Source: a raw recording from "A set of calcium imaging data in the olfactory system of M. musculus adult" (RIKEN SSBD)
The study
In vivo two-photon GCaMP imaging of the adult mouse olfactory system, from sensory neurons to mitral/tufted cells, comparing activity during nasal airflow and during odors at several dilutions.

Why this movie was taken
It is one trial of a concentration series (butyric acid and 'Hex' at several dilutions, plus blanks). A tracheotomized mouse receives artificial sniffing, one cycle per 0.6 s (inferred), and butyric acid 1:900 (inferred from the file label). GCaMP3 reports calcium in mitral/tufted cells, inferred to be dendrites in glomeruli. Both panels show the same 509 x 24 µm strip, 0.66 µm per pixel. Top: fluorescence in gray. Bottom: dF/F against the mean of 48-53 s; black no change, red +30%, yellow +80%, white +150% or more, blue -25%, cyan -50%. The 207 frames, 0.106 s apart, are each the mean of 3 scans and cover 48.0-69.8 s of a 73 s recording. Stimulus times are not recorded; onset near 55 s is inferred from other trials of the series, and the offset is unknown. Motion and bleaching are uncorrected, so drift can mimic signal; the bottom panel is blurred by 4 µm.

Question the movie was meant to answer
Does mitral/tufted cell calcium change around the time of this odor dilution, and if so where, when and in which direction?

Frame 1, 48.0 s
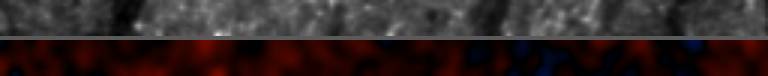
Mitral and tufted cells, the output neurons of the olfactory bulb, are probably being viewed here at their apical dendritic tufts. Each tuft normally fills one glomerulus, where axons from sensory neurons sharing one receptor type release glutamate onto it, while periglomerular and short-axon cells inhibit locally and across glomeruli. GCaMP3 brightens as calcium enters the depolarized dendrites. The strip fits that layout: finely grained, punctate neuropil forms patches very roughly the width of a glomerulus, separated by dark gaps that could be blood vessels or unlabelled tissue around the glomeruli.

The tracheotomy separates breathing from nasal airflow, so the artificial sniff sets the timing of sensory input. Airflow alone can drive some sensory neurons, and the trial asks whether dilute butyric acid adds excitation or inhibition to that rhythm, and in which glomeruli.

The cells are now in their pre-odor state, about 7 s before the inferred onset. Calcium sits slightly above the baseline mean over much of the strip and slightly below it in a few patches toward one end. Because this frame belongs to the baseline window, these weak, scattered deviations could be sniff-linked or spontaneous activity, noise or drift; one frame cannot separate them, and no glomerulus stands out as strongly active.

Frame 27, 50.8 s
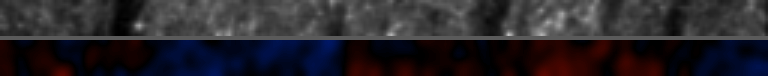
The mitral and tufted dendrites are still in their pre-odor state, but they are not idle: their calcium rises and falls about once every 0.6 s in every compartment, by roughly 5% around baseline. That is the inferred sniff period, and more than four cycles have already passed. Olfactory sensory axons are known to lock to the sniff rhythm (PMC7378796), so airflow is probably driving glomeruli without any added odor.

The glomeruli follow the rhythm at different phases. The brightest patch crests first, near 48.4, 49.0, 49.7 and 50.2 s, and most of the broad patch follows about 0.1 s later. Now the brightest patch is rising again while that part of the broad patch is still low, and the dip stops abruptly at a faint cleft, as expected if each glomerulus has its own receptor input and local inhibition.

A uniform focus shift would move all compartments at once, so the stagger favours calcium, and sideways movement with each cycle is only about 0.1 µm or less. Some out-of-plane motion could still add to it. An odor response will have to outlast or exceed these pulses.

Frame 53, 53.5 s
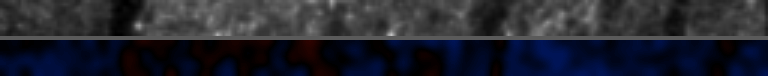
The mitral and tufted dendrites show no sustained calcium change before the inferred odor onset; they keep pulsing with what is probably the artificial sniff. The pulses continue about every 0.6 s at about the same size as before, and the mean has sagged by only about 2%, which slow drift or bleaching could explain.

The order among glomeruli is also unchanged. The brightest patch leads, the opposite end follows within about 0.05 s, and the end glomerulus and the far part of the broad patch come roughly 0.1 s after the brightest patch. Now the brightest patch has already sunk about 6% below baseline while the broad patch is still passing through it on the way down.

This order has held for some nine cycles, so airflow probably reaches or drives these glomeruli at different phases, through receptor differences or local inhibition. The end glomerulus pulses as clearly as its neighbours, which shows that it receives ongoing input before any odor. Rhythmic tilting of the tissue is less likely but not excluded.

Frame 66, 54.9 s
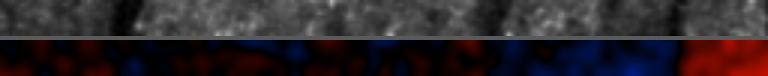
Mitral and tufted dendrites in one glomerulus, at the end of the strip, have just been strongly excited. Their calcium was about 6% below baseline at 54.8 s, in a sniff trough, and is now about 15-20% above it across the whole visible patch, two to three times their usual sniff crest. The rise stops at the dark gap bordering it. A focus shift should not pick out one compartment this sharply while its neighbour stays low. More likely, sensory axons carrying a receptor sensitive to this odor have begun releasing glutamate onto that tuft, with tufted cells and dendritic spikes perhaps speeding the rise. The timing matches the inferred onset, but one moment cannot yet show whether the response lasts.

The other glomeruli have not joined in. They are climbing out of an ordinary trough, within the amplitude of the sniff pulses, so their values are no evidence of lateral inhibition. Until now the whole strip had kept its 0.6 s rhythm, up near 53.9 and 54.5 s and down near 54.1 and 54.7-54.8 s, so the response begins early in a rise of that cycle.

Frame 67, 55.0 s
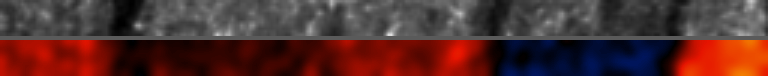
Mitral and tufted excitation has appeared in several glomeruli within about 0.1 s of the first. In the end glomerulus that fired first, dendritic calcium has climbed to roughly 40% above baseline, continuing its rise. The tufts at the opposite end and those in the nearer half of the broad patch have jumped from near baseline to about 20% above it, while the rest of the broad patch has begun to rise only weakly, to about 5-8%. At about 220 µm, that patch is wider than a typical glomerulus, so it probably holds at least two tufts with different input.

The compartment between the broad patch and the first responder remains about 5% low, so excitation is not simply passing from neighbour to neighbour. The stagger more likely reflects receptors of differing odor sensitivity, or airflow-driven input, reaching threshold at different times in a sniff. This compartment was due for a sniff crest about now and has only reached about 3-5% below baseline, so it may have been briefly held down by lateral inhibition. A change in airflow as the odor valve opens could do the same. The newer rises already exceed the usual sniff crests.

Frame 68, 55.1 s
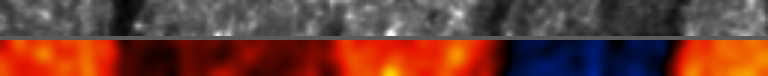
Excitation is building in three groups of mitral and tufted dendrites, while their neighbours stay largely out of it. The tufts at the opposite end and in the nearer half of the broad patch have climbed from about 20% to roughly 30-55% above baseline, with a spot higher still. They have nearly caught up with the first responder, whose rise is slowing at just under 50%. A lag near 0.1 s followed by similar amplitudes suggests glomeruli recruited at slightly different times within one sniff.

The active half of the broad patch, about 90-100 µm wide, now ends abruptly at a faint dark cleft, beyond which calcium is raised by only about 10%, though it is slowly climbing. This strengthens the reading of two glomeruli with different receptor input, and makes motion an unlikely cause.

The silent compartment remains about 5% low between two strongly active neighbours. It should just have passed a sniff crest, so an expected pulse was weakened. Lateral inhibition is possible, and so is a shift of nasal airflow at odor delivery. Odor and airflow drive cannot yet be separated.

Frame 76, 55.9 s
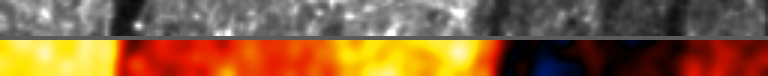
The mitral and tufted dendrites now split by time course: one glomerulus has fired transiently while others sustain their response. Calcium in the first responder peaked around 55.4 s at about 65% above baseline, then fell to about 20% by now, losing half its height in roughly 0.4 s. A fall this quick suggests that excitation weakened sharply. It has not rebounded although more than one 0.6 s sniff has passed since its onset, which favours feedback inhibition or fading sensory input over simple repetition with each sniff.

The opposite end and the nearer half of the broad patch instead climbed to about 100% and 80%, perhaps summing input over successive sniffs. The rest of the broad patch joined at nearly the same time but rose more slowly, ramping from about 10% at 55.1 s to 40-45% at 55.4 s. It then dipped to 20-30% and is rising again, so this more weakly driven tuft follows each sniff.

The silent compartment crested about 5% above baseline near 55.4 s and sank back, a normal sniff pulse. Its return to ordinary pulsing while neighbours strengthened weakens the case for lasting lateral inhibition there.

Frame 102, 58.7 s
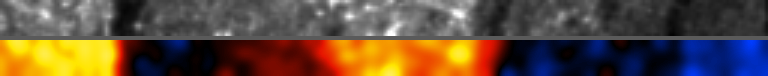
Mitral and tufted dendrites in the first responder have passed from excitation into suppression. Their calcium fell to near baseline by 56.4 s, then to about 15% below it by 57.3 s, where it has stayed. Their sniff pulses have vanished too: they swung by about 5% around baseline before the odor and now vary by less than 1%, while the neighbours still pulse. Focus drift would lower the signal but not remove its rhythm, so these cells have probably lost their ongoing airflow-driven activity, through periglomerular or lateral inhibition or silenced sensory input. A blank trial shows neither the fall nor the loss of pulses. The silent compartment stays near baseline and pulses, so the suppression is selective.

The opposite end and the nearer half of the broad patch still hold about 80% and 60%. Such persistence needs continuing drive, but both have eased, the broad patch's half sooner. The weaker half keeps pulsing with each sniff on a level that sinks from about 35% toward 5-15%, and its far part is now at baseline in a trough. Adaptation or inhibition could explain these declines.

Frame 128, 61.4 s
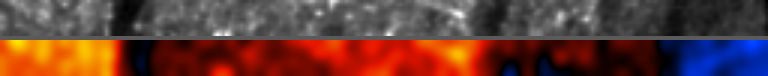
Mitral and tufted dendrites at the opposite end and in the nearer half of the broad patch are still excited, but their calcium is slowly running down. It has eased from about 80% to 55% above baseline at the end, and from about 60% to 35% in the broad patch, with a small pulse on every sniff. The first responder lost half its peak in about 0.4 s, so these slow declines mean that sensory drive is continuing while it adapts, or that inhibition is trimming its release. Bleaching is a poor explanation, because the silent compartment shows no matching decline.

The broad patch's weaker half and the silent compartment pulse together every 0.6 s, both low at 60.5 s and near a crest now. Before the odor the silent compartment led by about 0.1 s, and in a blank trial it keeps that lead throughout, so the odor has probably shifted the sniff phase of at least one of them.

The first responder has stayed about 15% low without pulses for over 4 s. Its suppression has not lifted as its excited neighbours weakened, so inhibition scaling directly with their activity looks less likely. Silenced sensory input is an alternative.

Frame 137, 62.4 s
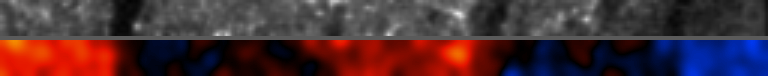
Mitral and tufted dendrites that were still excited are losing calcium faster, as though their drive is weakening. At the opposite end, calcium eased from about 55% to 50% above baseline by 62.1 s, then dropped to about 35%. Averaged over whole sniffs, it fell by about 5 points per sniff before and is now falling by roughly 10. The broad patch's nearer half slipped more evenly, from about 30-35% to 20%, with its strongest spot beside the gap persisting.

Part of the last drop is a sniff trough: the weaker half and the silent compartment dipped around 61.7 s, recovered at 62.0-62.1 s and are low again now. The loss over the whole cycle is greater than that trough, so it is real. This may be the start of odor offset: in other trials of the series, weaker butyric acid or 'Hex', the excited glomeruli also begin to collapse near 61.5-62 s. Deeper adaptation or inhibition could add to it.

The first responder remains about 15% low without pulses, so its suppression still outlasts its neighbours' strongest firing.

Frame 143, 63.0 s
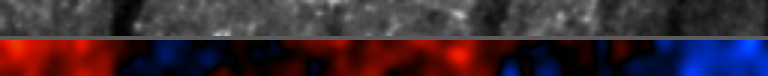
Mitral and tufted dendrites at the opposite end are losing their excitation in sniff-sized steps. Their calcium sagged to about 30% above baseline at 62.5 s, rebounded to about 37% at 62.7 s and has now fallen to about 20%, unevenly, with one spot staying higher. Each sniff therefore still delivers some input, but more calcium drains than arrives. The latest fall, nearly half of the height in 0.3 s, is about as fast as the first responder's decay after its peak, so drive has probably become weak, through odor offset, adaptation or inhibition.

The weaker half of the broad patch and the silent compartment again rose at 62.5-62.7 s and dipped by 62.8-63.0 s, and both crest slightly before the end does. A focus shift shared by the whole strip would not stagger them, so the step is mostly calcium, and the end's net loss between troughs far exceeds theirs.

The nearer half has dropped from about 20% to 12%, with its spot persisting, so both strongly driven tufts are winding down. The first responder remains 15-20% low without pulses.

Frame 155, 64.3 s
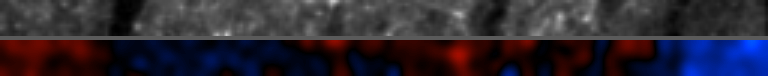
Mitral and tufted dendrites at the opposite end are still being driven in pulses, on an excitation that is running out. Their calcium rebounded to about 25-27% above baseline at 63.2-63.3 s and 22% at 63.9 s, with troughs near 12% at 63.7 s and 7% now. So part of the fall at 63.0 s was a trough rather than lost drive, but the falling crests show that each 0.6 s sniff probably brings less excitation, through odor clearance, adaptation or inhibition.

The weaker half and the silent compartment were already low at 63.5 and 64.1 s, about 0.2 s before the end's troughs, and the silent compartment was recovering while the end still fell. Repeating that order favours glomeruli with different sniff phases over one uniform focus shift. The end now lags the silent compartment by more than before the odor, when the difference was only about 0.04 s, so the odor seems to have altered their timing.

The nearer half has sunk to 5-10% on average, pulsing weakly, and its spot by the gap stays higher. The first responder stays about 17% low without pulsing.

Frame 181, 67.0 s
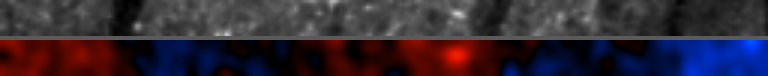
The odor-driven excitation of mitral and tufted dendrites has largely run down, leaving at the opposite end a weak pulse that probably follows each sniff. Calcium there crests at about 16-20% above baseline every 0.6 s, at 64.5, 65.1, 65.7, 66.3 and 66.9 s, and sinks to about 3-5% between crests. The crests have almost stopped shrinking. Pre-odor troughs lay about 5% below baseline, so a small residue remains, while the pulse itself is somewhat larger than before the odor.

The broad patch's nearer half pulses faintly with the end. Its weaker half pulses too, but around a level a few percent below baseline. The silent compartment is raised at 64.3 and 66.1-66.2 s and low at 64.7 s and now because it leads the end by about 0.15 s, a quarter of a cycle, which supports different sniff phases.

The first responder stays about 17% low and pulse-free as its neighbours quieten, so inhibition needing their strong firing looks unlikely. Its cells probably still lack airflow-driven input or are tonically inhibited. The persistent spot lies opposite a dimmed edge across the gap, and the tissue has shifted sideways by about 0.4 µm, so displacement may contribute to it.

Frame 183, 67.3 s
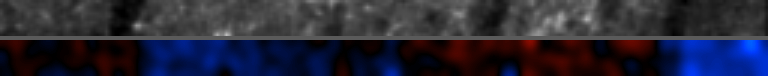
The mitral and tufted dendrites at the opposite end have fallen into another pulse trough, as the 0.6 s sniff cycle predicts, while the silent compartment rises. Calcium at the end drops from about 12% above baseline to almost baseline, mostly by 67.2 s, and the broad patch's nearer half loses its faint rise. The silent compartment turns from about 3% low to a few percent raised as the end reaches its trough. Its earlier raised moments, 64.3 and 66.1 s, lie whole sniffs before this one. It therefore runs about a quarter of a cycle ahead of the end, as airflow driving glomeruli at different phases would predict. Tilting tissue could look similar.

The spot beside the gap falls from about 30% to 10% in 0.2 s, faster than the first responder lost calcium after its peak, as its bright structure dims. Focus motion therefore probably contributes, and the spot is poor evidence for lingering odor drive. The dimmed edge opposite barely changes, so a simple sideways shift does not explain both.

The first responder remains about 17% low, with no sign of recovery.

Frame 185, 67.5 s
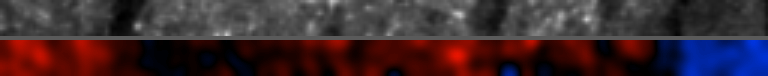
Mitral and tufted dendrites at the opposite end have fired another pulse, probably driven by the next artificial sniff. Their calcium climbs from near baseline to about 7%, then 16% above it, within 0.2 s. The crest matches those of the preceding four or five cycles, so the pulses are no longer shrinking much. That suggests a fairly steady airflow drive, perhaps with some residual odor.

The silent compartment rises to about 10% at 67.4 s and is already easing while the end still climbs, so it again leads by roughly 0.1-0.2 s. The first step up is shared by most of the strip, so motion may contribute, but a uniform focus shift would not produce this divergence.

The broad patch's nearer half pulses weakly with the end, and its weaker half only regains baseline. The spot by the gap returns to about 30% as its structure re-brightens, consistent with focus motion. The first responder stays about 17% low without a clear pulse, although it pulsed with every sniff before the odor.

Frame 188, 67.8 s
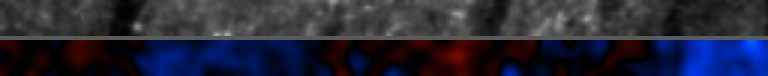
Mitral and tufted dendrites at the opposite end are draining calcium from their latest pulse, probably as sniff-driven input lapses. They hold about 14-16% above baseline until 67.6 s, halve by 67.7 s and are almost at baseline now, about 0.5-0.6 s after the previous trough. Emptying this completely suggests that little sustained odor drive remains. The fall need not involve motion: if baseline itself contains airflow-driven calcium, as the first responder's drop below it suggests, the true decay is less steep than it looks.

The silent compartment and the broad patch's weaker half begin falling by 67.5-67.6 s, before the end has clearly dropped. This supports glomeruli following one sniff at different phases, though tilting tissue could also stagger the fall. The weaker half settles roughly 5-10% below baseline, while the nearer half stays just above it across the faint cleft. The weaker half's pulses therefore ride on a lowered level, through lost tonic input, inhibition or slow drift.

The first responder stays about 16-18% low, with no real deepening.

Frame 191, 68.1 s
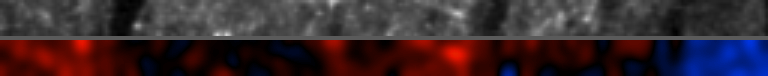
The mitral and tufted dendrites are answering another sniff, and the glomeruli again join in order, with the silent compartment first. Its calcium rises to about 5% above baseline by 67.9 s, while the opposite end and the weaker half are still in their trough. The end then jumps to about 11% at 68.0 s and 13% now, as the silent compartment is already easing. This lead of about 0.1 s is cleaner than in the last cycle, whose first step was shared, and it favours different sniff phases, though tilting tissue is not excluded.

The end's crest comes 0.6 s after the last and is nearly as high, as fairly steady airflow drive would predict. The nearer half rises with it to about 10%, while the weaker half climbs only back to baseline. The spot by the gap recovers to about 30% as its structure re-brightens, so focus motion may still add to it.

The first responder stays about 15% low without a clear pulse. It followed every sniff before the odor, so it does receive airflow input normally, and that input, or the cells' response to it, is still silenced.

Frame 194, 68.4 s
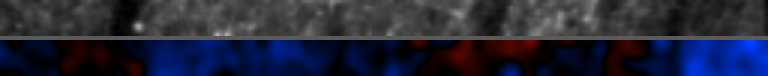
The mitral and tufted dendrites are draining calcium from another pulse, and the glomeruli leave it in the same order in which they joined. The silent compartment is already slightly low at 68.2 s, while the opposite end still holds about 8% above baseline. By now the compartment is back at baseline as the end sinks to about zero, 0.5-0.6 s after its last trough. This lead of roughly 0.1-0.2 s, on both the rise and the fall, rules out a uniform focus shift and fits glomeruli following one sniff at different phases. Rhythmic tilting of the tissue remains possible.

The broad patch's weaker half returns to roughly 7-9% below baseline, as in the last trough. This time the nearer half also slips to baseline or slightly below, so little sustained odor drive seems left there. The spot by the gap fades from about 30% to 10%, again probably partly focus motion.

The first responder remains about 16% low, outlasting yet another cycle without a clear pulse.

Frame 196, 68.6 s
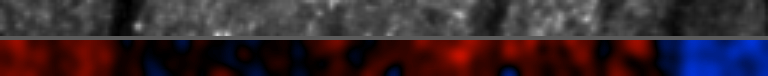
Mitral and tufted dendrites are answering the next sniff, and once more the silent compartment responds first. Its calcium reaches about 7-8% above baseline by 68.5 s, while the opposite end is still near zero and the broad patch's weaker half is still low. About 0.1 s later the end jumps to roughly 11% and the silent compartment has stopped rising. "Silent" therefore fits this glomerulus only for the odor, since airflow probably drives it on every sniff, as it did before the odor.

The weaker half again climbs only from about 6-9% low to baseline, as if still receiving sniff input on a lowered tonic level, or on drift. The nearer half rises with the end to about 7%, and the spot by the gap recovers to about 25%, again perhaps partly focus motion.

The first responder stays about 15% low without a clear pulse, although its pulses were once as large as its neighbours'. Tissue motion strong enough to create the neighbours' pulses should still modulate this glomerulus, so its silence favours calcium, not motion, as their main source.

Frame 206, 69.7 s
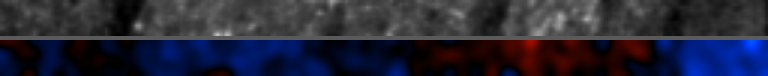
The mitral and tufted dendrites complete another sniff-like pulse in which the silent compartment again leads, then begin a further one. The opposite end drains from about 11% above baseline to near zero by 69.0 s. The silent compartment rises to about 5-10% at 69.2 s with the end still only faintly raised, and is already easing as the end reaches about 13% near 69.3 s. Now the compartment is up again while the end sits at or slightly below baseline, so little sustained odor drive is left.

The spot by the gap peaks with the end and drops to about 5%, showing no lasting excitation of its own. The silent compartment's fine structure dims and sharpens slightly with its pulses, so focus motion may contribute a little.

The weaker half swings between about 10% low in the trough and baseline at the crest. The first responder remains about 16% low, some 13 s after its decrease began, apart from a rise of a few percent near 69.3 s. That one small step is too brief to call recovery. Its lost pulses make suppression or lost airflow-driven input likelier than drift, and its early excitation and its neighbours' longer responses stand well above the sniff pulses.

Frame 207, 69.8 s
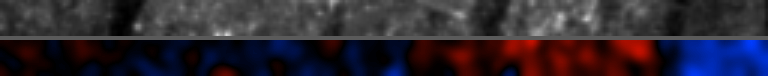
The mitral and tufted dendrites of the "silent" compartment continue another sniff-like pulse, again ahead of the opposite end. Their calcium climbs from about 2-6% to 10% above baseline over most of the compartment. The last peak, near 69.2 s, lies 0.6 s back, as expected if airflow drives this glomerulus on every cycle. The opposite end has only edged from slightly low to around baseline, and the movie stops before its crest.

The broad patch's nearer half is at baseline as it leaves its trough. Its weaker half has also begun to rise, so shared motion may add slightly.

The first responder is still about 16% low, without its pre-odor pulses. Across the trial, this dilution was probably followed by a brief excitation there and then a lasting suppression of its airflow-driven activity, and by longer, adapting excitation at the opposite end and in the nearer half. A blank trial of the series shows sniff pulses and slow shifts of less than about 10%, but neither the excitations nor the suppression, so these follow the odor, not the airflow alone. The offset time remains unrecorded.

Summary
Mitral and tufted dendrites in each glomerulus collect glutamate from sensory axons sharing one receptor type, while local interneurons inhibit them; GCaMP3 reports the resulting calcium. From the first frame every compartment pulses by about 3-6% every 0.6 s, probably with the artificial sniff. At 54.9 s an end glomerulus, the first responder, became excited, followed within about 0.1 s by the opposite end and the nearer half of the broad patch. The first responder peaked at about 65% near 55.4 s, fell below baseline by about 56.5 s and stayed about 15-17% low to the end, with its sniff pulses almost abolished. The other two reached about 100% and 80% by 55.9 s, then ran down over some 8-10 s through adaptation, inhibition or odor clearance, with the opposite end falling faster after about 62 s. The broad patch's weaker half ramped up more slowly to about 40-45%, and faded to near or below baseline. The compartment between the broad patch and first responder kept pulsing but showed no sustained response.

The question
Yes for place, timing and direction; the exact stimulus times stay unknown. Increases begin at 54.9 s in the first responder and 55.0 s at the opposite end and in the broad patch's nearer half; the 55.1 s frame shows all three beside a slightly low neighbour. Their size, sharp borders and persistence (55.9-61.4 s) exceed the sniff pulses and argue against motion. The first responder then reverses to a lasting decrease (56.9-69.8 s; see 63.0 s). Its loss of sniff pulses, while its neighbours keep theirs, points to suppressed or lost input, not drift. A blank trial shows only sniff pulses and slow shifts of up to about 10%, while butyric acid 1:100 and 1:8100 repeat the early excitation and the pulse-free decrease, so the responses very probably belong to the odor. Offset is probably near 61.5-62 s, when excited glomeruli in the 1:8100 and 'Hex' trials also collapse.

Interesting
1. The first responder fires briefly, then loses both calcium and sniff pulses for about 13 s, without tracking its neighbours' decline. At 1:8100 the same glomerulus is suppressed but recovers, with large pulses, from about 63.5 s. Silenced sensory axons or prolonged inhibition could explain this; elsewhere, more sensitive mitral/tufted glomeruli tend to lose more of their response at higher concentrations (PMC11908152, preprint). I am confident of the transient and the decrease, not of the mechanism. Presynaptic imaging with local GABA block would separate them.

2. Glomeruli follow airflow at different phases, and butyric acid shifts them. The compartment without a sustained response leads the opposite end by about 0.04 s before the odor and 0.14 s late; its lead over the broad patch's weaker half vanishes during the response and then returns. Phases stay fixed in the blank. Confidence is moderate: sideways motion per sniff is about 0.1 µm or less, but some focus change remains. Record sniff timing, change or stop the sniff, and image faster with motion correction.

3. The broad patch splits at a faint cleft into strongly and weakly responding halves, probably two glomeruli with different receptor input. Confidence is fairly high for the functional border, moderate for anatomy. In the 'Hex' trial the order reverses, the weak half responding more strongly, which supports two receptors. Label glomerular borders or receptor-specific axons to confirm it.

